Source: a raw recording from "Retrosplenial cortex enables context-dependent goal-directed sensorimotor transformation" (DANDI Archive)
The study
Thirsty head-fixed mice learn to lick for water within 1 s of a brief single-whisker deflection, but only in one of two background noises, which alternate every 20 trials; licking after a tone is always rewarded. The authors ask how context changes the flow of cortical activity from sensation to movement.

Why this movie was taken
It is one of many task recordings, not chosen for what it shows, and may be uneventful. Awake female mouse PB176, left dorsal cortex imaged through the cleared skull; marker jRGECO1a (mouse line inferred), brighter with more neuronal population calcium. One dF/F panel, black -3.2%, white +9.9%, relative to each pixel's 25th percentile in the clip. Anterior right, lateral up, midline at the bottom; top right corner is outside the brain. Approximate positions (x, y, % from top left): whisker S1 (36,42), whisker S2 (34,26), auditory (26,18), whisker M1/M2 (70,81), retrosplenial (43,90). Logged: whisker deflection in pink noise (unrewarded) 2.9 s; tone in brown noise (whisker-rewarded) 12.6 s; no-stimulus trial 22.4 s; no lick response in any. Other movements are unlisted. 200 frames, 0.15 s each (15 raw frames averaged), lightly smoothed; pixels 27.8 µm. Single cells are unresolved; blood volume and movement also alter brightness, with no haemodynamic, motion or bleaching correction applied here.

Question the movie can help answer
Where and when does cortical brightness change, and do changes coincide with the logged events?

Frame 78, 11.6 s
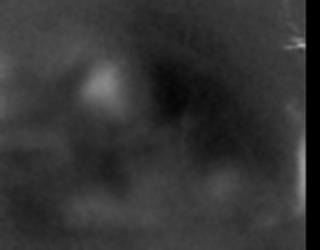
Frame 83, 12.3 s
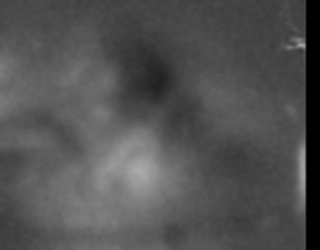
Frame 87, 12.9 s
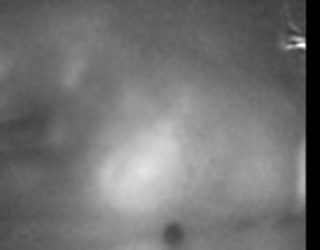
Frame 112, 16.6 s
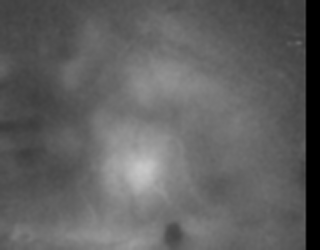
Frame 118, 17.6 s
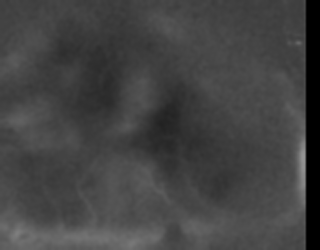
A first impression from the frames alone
A tone with no logged lick is followed by a >3 s limb-cortex plateau and near-loss of the flickering regime. The frames show limb cortex surging at 12.9 s and staying strongly active to about 16.6 s, while whisker and tongue/jaw cortex stop their frame-to-frame flares; compact flashes and troughs return from about 17.4 s. Established: movement and arousal reduce slow synchronized fluctuations in barrel cortex. Inference: the tone triggered a postural or limb movement, or an arousal switch, without a logged lick. A miss may therefore be an alternative body response rather than an ignored cue, and flicker amplitude may be a usable readout of cortical state.

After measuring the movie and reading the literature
Missed tone, limb-area surge, and a calmer cortex
Once, after a tone that drew no logged lick, the limb area of a mouse's cortex stayed bright for nearly 4 seconds while the large flickering in whisker and face areas fell by about three quarters; body movement, an undetected lick or a rise in alertness are ordinary explanations that the recording cannot tell apart.

What cannot be tested comes first: no body or face video, pupil or lick-sensor trace was available, and no other movie contains a missed tone. So the sight is firm and its cause is inferred.

The sight is as described, with limits. From 12.90 to 16.65 s limb cortex stays above 4.5% dF/F, peaking at 9.7%. Flicker in whisker and tongue/jaw cortex drops from 1.97 to 0.49 % per frame; 0 of 122 other windows is lower, and moving the ROIs does not matter. It is not the whole cortex: 21% of blocks do not fall. Orofacial, anterior motor, retrosplenial and vessel signals rise too, and limb cortex had risen briefly at 12.3 s, before the tone.

The plateau is not a signature of a missed tone. Six long plateaus were counted in five calcium clips; four began within 0.5 s of a stimulus, and the other three of those four were licked trials. The same mouse gives a similar map after a licked tone (r 0.90) and after a no-stimulus trial (r 0.89). No such plateau followed within 0.5 s of 10 other no-lick events. That favours a tone-triggered bout over chance, but also raises the odds of an unlogged lick, about 40%. In one tdTomato mouse limb cortex barely changes (0.1%), though midline and vessel brightening may be vascular.

Flicker loss does not regularly go with limb activity: only 1 of 6 plateaus is the calmest window of its clip, and two early ones are more variable than the 3 s before. Strong flicker appears only in the 2 of 5 clips from about 95% through a session. In the second of these flicker declines late as limb signal rises, without a tone, but it had begun to decline earlier. I infer that a movement or arousal bout interrupts a quiet, synchronized late-session state. Mouse, session time and engagement are confounded. Movement proxies are weak: the off-brain edge also changes at 3.0 and 3.9 s, with no plateau.

Constant averaging, smoothing and baseline subtraction could not create a 4-s drop, but hide changes above 3.3 Hz.

The passages read of the source paper do not treat this. Jacobs et al. is nearest: fluctuations are global, strongest in somatomotor cortex and higher before misses. Sound-evoked body movement and arousal are also known, and limb-cortex signal covaries with limb movement in a lick task. What is left is one clear example combining known phenomena. Aligning the study's face video and piezo trace to all missed tones would decide it.

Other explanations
(1) Unlogged licking or mouthing (below sensor threshold, or outside the response window): about 40%, overlapping the explanation above. For: 4 of 6 long plateaus began within 0.5 s of a stimulus, and the other 3 of those 4 were licked trials; orofacial signal (tjM1 4.2, ALM 4.0) is nearer the licked tone (4.9, 5.4) than limb-only bouts (0.4-1.0, 1.1-1.5). Against: a no-lick-trial bout at 13.5-16 s also has it (ALM 3.3), though licks there might also be unlisted.
(2) Spontaneous bout coinciding with the tone: about 12%. For: limb rise at 12.3 s before the tone; 2 of 6 long plateaus have no stimulus within 1 s. Against: 0 of 10 other no-lick events has one.
(3) Blood, motion or light as main cause: about 7%. For: no haemodynamic or motion correction; midline vessel strip rises to about 8%; in tdTomato RSC averages +1.7% and peaks above 4% after tone and lick. Against: tdTomato limb 0.1%, map r 0.32, 0 long plateaus after 2 licked tones. One control mouse only, and the vessel/midline part of the plateau may be vascular.
(4) Deliberate alternative response to the cue: about 5%, untested.

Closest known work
Nearest: PMC7758730 (opened), Jacobs 2020. Same: widefield calcium in task mice; low-frequency fluctuations are global, change most in somatomotor cortex, are higher before Miss than Choice trials, and fall for a prolonged time after reward. Differs: 3-6 Hz in quiescent windows; this movie's 0.15-s frames only reach 3.3 Hz, and the drop follows a missed cue. Left as new: one example of such a drop with a limb-area plateau after a missed tone.
PMC9905016 (opened), Bimbard 2023: sounds evoke stereotyped uninstructed body movements and arousal changes that explain V1/hippocampal activity; no task, no limb cortex.
PMC13326863 (opened), Zimmer-Harwood 2026: tones trigger whisking, whole-body twitches and pupil dilation; auditory cortex cells.
PMC7332290 (opened): head-fixed lick task; limb and face cortex signals covary with hindlimb, whisker and tongue movement.
PMC5883328 (opened): arousal changes potential across cortical areas.
Poulet & Petersen 2008 and Reimer 2014 seen only as citations; not opened.

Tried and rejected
Flicker loss as clipping, duplicate frames, a smooth ramp or ROI choice: rejected. Averaging and excerpting: the 15-frame average is the same throughout and hides changes faster than 3.3 Hz, so it cannot make flicker fall for only 4 s but leaves faster activity unseen; the per-pixel 25th-percentile baseline is a constant and cancels in frame differences; light smoothing is constant too. The 30-s excerpt limits the null to 122 windows and cannot give a rate for missed tones. Choosing this event after seeing the film makes its rank (0 of 122 lower) descriptive, not a p value.
General rule 'limb plateau lowers flicker': 3-s limb mean vs flicker r = -0.80 here, +0.53, +0.12, +0.49 in early clips, -0.45 in the other late clip; rejected as general. Tone specificity: 5 of the 6 long plateaus did not follow a missed tone, 4 of 6 followed no tone at all. Spectral split of tjS1: inconsistent between segments, not used.

